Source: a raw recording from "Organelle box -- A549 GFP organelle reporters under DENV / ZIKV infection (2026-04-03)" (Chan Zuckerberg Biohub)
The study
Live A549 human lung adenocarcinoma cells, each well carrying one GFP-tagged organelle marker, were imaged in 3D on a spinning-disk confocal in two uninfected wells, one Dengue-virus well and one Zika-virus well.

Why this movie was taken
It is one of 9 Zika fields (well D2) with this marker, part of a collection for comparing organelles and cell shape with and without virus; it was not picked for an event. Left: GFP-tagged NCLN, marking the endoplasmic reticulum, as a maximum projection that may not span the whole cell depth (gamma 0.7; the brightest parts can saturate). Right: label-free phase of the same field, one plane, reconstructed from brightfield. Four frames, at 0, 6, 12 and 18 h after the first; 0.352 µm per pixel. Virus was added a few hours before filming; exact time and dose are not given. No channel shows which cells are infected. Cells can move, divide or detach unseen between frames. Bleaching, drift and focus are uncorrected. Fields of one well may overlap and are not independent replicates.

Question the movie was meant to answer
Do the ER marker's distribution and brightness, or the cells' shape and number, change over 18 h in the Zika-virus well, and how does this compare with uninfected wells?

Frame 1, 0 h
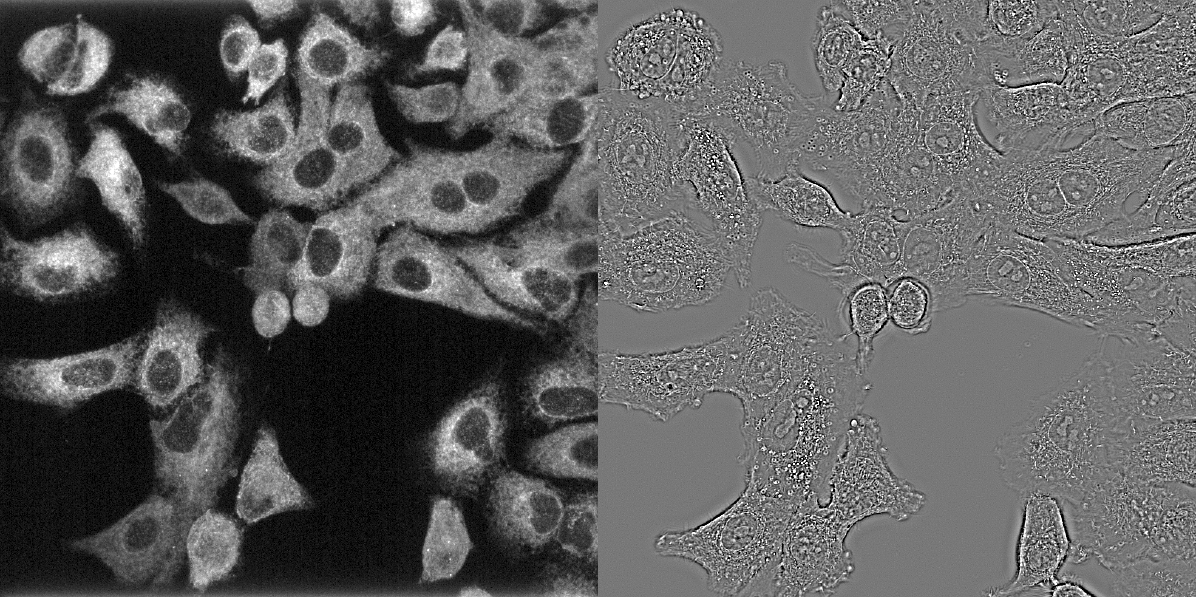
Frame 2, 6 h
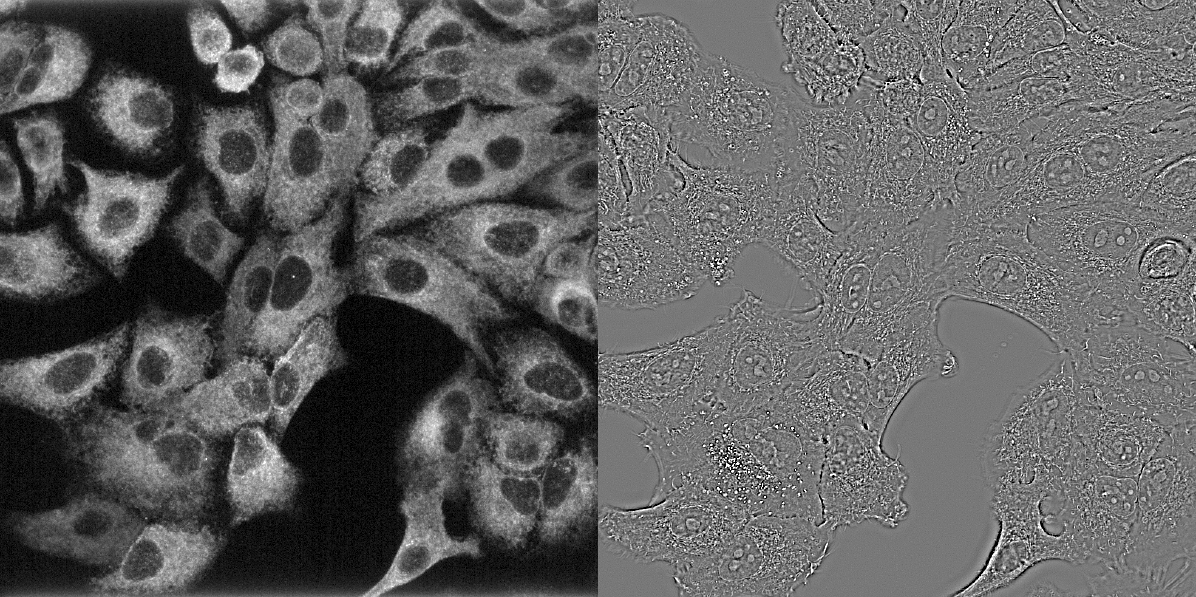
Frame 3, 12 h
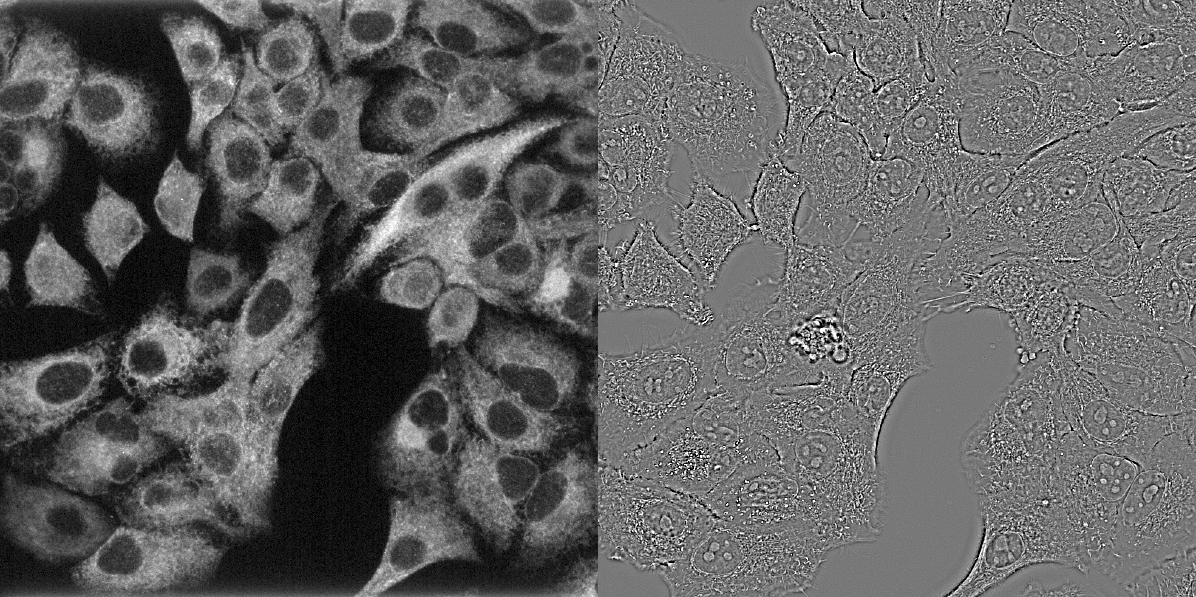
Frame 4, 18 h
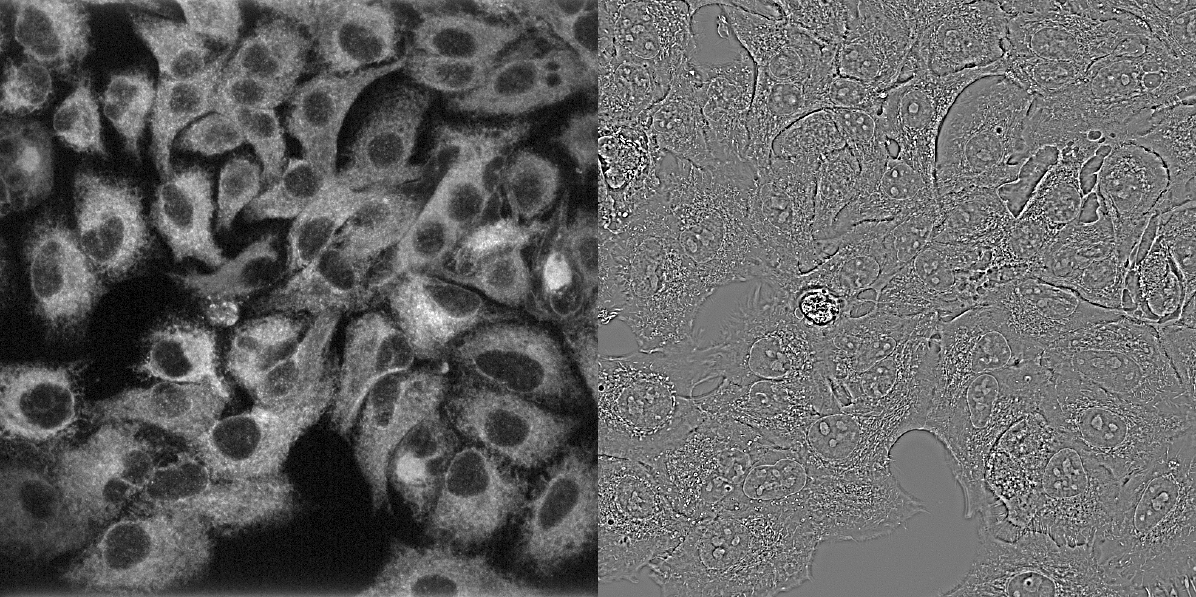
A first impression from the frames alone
A coarse, hole-riddled ER network may precede collapse into a one-sided juxtanuclear crescent. At 12 h this cell has a dense NCLN ring around a dark nucleus, with a coarse, perforated outer network unlike the fine mesh of its neighbours. At 18 h the probable same cell is smaller, its NCLN is concentrated on one side of the nucleus, and its outer network is reduced. It could be an intermediate on the way to a compact mass, or a separate vacuolating response. Flavivirus-related vacuolation is known from other work; the order proposed here is a guess from two frames.

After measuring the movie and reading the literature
ER frays, then retreats to one nuclear side
In one lung cell of a Zika-virus well the endoplasmic reticulum turned coarse and holey at its edge and six hours later lay mostly beside the nucleus, but only 1 of 7 other tracked cells with dense masses showed a similar order, so holes do not look like a required first step.

Two tests this idea needs could not be made: no channel marks infected cells, and my hole detectors failed, marking gaps between cells and not isolating visibly holey ones. What follows on holes is by eye.

The endoplasmic reticulum normally fills a cell as a fine mesh. The reader saw one cell whose mesh became coarse and holey at 12 h and gathered beside the nucleus at 18 h, and proposed that the first state leads to the second.

The change is visible in this one cell: fine at 0 and 6 h, round holes at 12 h, a bright one-sided zone with ragged strands at 18 h. The 12-18 h identity is probable (nuclear match 0.68 against 0.62). Signal grows on the right and falls to near background on the upper left while the local sum hardly changes, though neighbours contaminate it. Phase still shows a thin spread margin without ER. A maximum projection could exaggerate brightness where the cell is thicker.

The cell is not outside the uninfected range. Its asymmetry, 2.16, and compaction, 2.45, are exceeded by some uninfected measurements, up to 2.32 and 2.85, although at 18 h its compaction just tops the 34 uninfected nuclei measured. Uninfected cells also show loose peripheral ER, one-sided ER and some edge holes. I saw no uninfected cell combining a mass with many holes, in one field from each of two wells.

Order was checked in seven hand-picked cells with masses in three Zika movies. One of seven, in ZIKV_1, fits the reader's order: broken outer ER at 0-6 h, sharp mass at 12 h. Four of seven have a bright zone or mass before or together with clear raggedness or holes. Two of seven never show holes. The mass-first cases are weaker than they look: two have compaction at 0 h within the control range, and one of these falls later from 2.98 to 1.95. Six-hour gaps could hide a brief stage.

So holes do not look obligatory, but the true order remains unsettled. The best reading, about 50%, is withdrawal of ER toward the nucleus in virus-exposed cells with holes as a variable accompaniment; ordinary variation is the main rival, about 30%. Cause and hole identity are untested.

The literature makes the general picture ordinary. Zika-infected HeLa cells concentrate ER near the nucleus as the rest grows sparser, crescent-shaped dense ER is known, and ER-derived vacuoles are reviewed. What is left is only the timing of holes relative to compaction in single cells.

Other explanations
1. Perforated stage as a necessary intermediate (the reader's idea): fits the focal cell and 1 of 7 others; 2 of 7 show no holes, but a brief stage inside a 6 h gap cannot be excluded. About 10%; as one of several routes it stays possible.
2. Ordinary ER variation in a motile or crowded A549 cell: an uninfected U2_7 cell has one-sided ER at 0-12 h and a coarse loose network at 12 h, U1_6 cells have beaded edge holes, and asymmetry and compaction reach 2.32 and 2.85 in controls. Against: none of these combined many holes with a mass, by eye. About 30%.
3. Holes are droplets, endosomes or vacuoles that exclude NCLN: phase shows no strongly refractile droplets at the main holes; untested, compatible with the best explanation.
4. Response to the adjacent dying clump (touching at 12 h): about 5%, untested; cell B has no such neighbour.
5. Wrong cell at 18 h: about 5%.
Processing: a maximum projection can merge layers, hide or fake holes where cell thickness changes, and brighten a thicker side; gamma was inverted for measurements but saturation and reduced size remain. A field-wide focus or display change is unlikely because neighbours in the same frames keep fine ER, but thickness could contribute to the one-sided brightness.

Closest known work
Nearest, PMC10754076 (opened): live imaging of Zika-infected HeLa cells; the ER network becomes sparser while clusters grow, merge and converge into perinuclear compartments holding about 51% of ER, against 27% in control regions. Same: sparse ER with perinuclear concentration over hours. Differs: viral antigens stained, luminal marker, no perforated stage in the passages read. Left as new: only the per-cell timing of edge holes relative to compaction, in a handful of unmarked cells.
PMC7708840 (opened): crescent-shaped dense central ER overlapping dsRNA in Zika-infected cells; no order of events in the passages read.
PMC9640912 (opened): perinuclear ER signal rises in single live dengue-infected cells; no holes in the passages read.
PMC6971992 (opened): review citing Monel 2017 for ER-derived vacuoles in Zika-infected cells; Monel itself (PMC5470047) could not be opened.
PMC7508361 (opened): vacuolation in Zika-infected human myoblasts by EM, 48 h.
PMC8699624 (not opened, abstract): toroidal Zika viroplasm and microtubules.

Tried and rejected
Enclosed dark-hole detector: 39-115 detections per frame, similar in uninfected and Zika fields, mostly cell gaps. Band texture score: did not isolate visibly holey cells. Automatic mass finder: marked ordinary or overlapping cells and its printout was cut off, so no automatic mass counts are claimed. Nuclear segmentation missed many mass cells, so one-sidedness is descriptive. Compaction ratio: separates cell A at 18 h (3.29) and cells B and D at 6 h (2.98, 3.15) from the control maximum 2.85, but not the focal cell (2.45), and does not confirm masses in B and C at 0 h. A fourth Zika movie could not be opened.

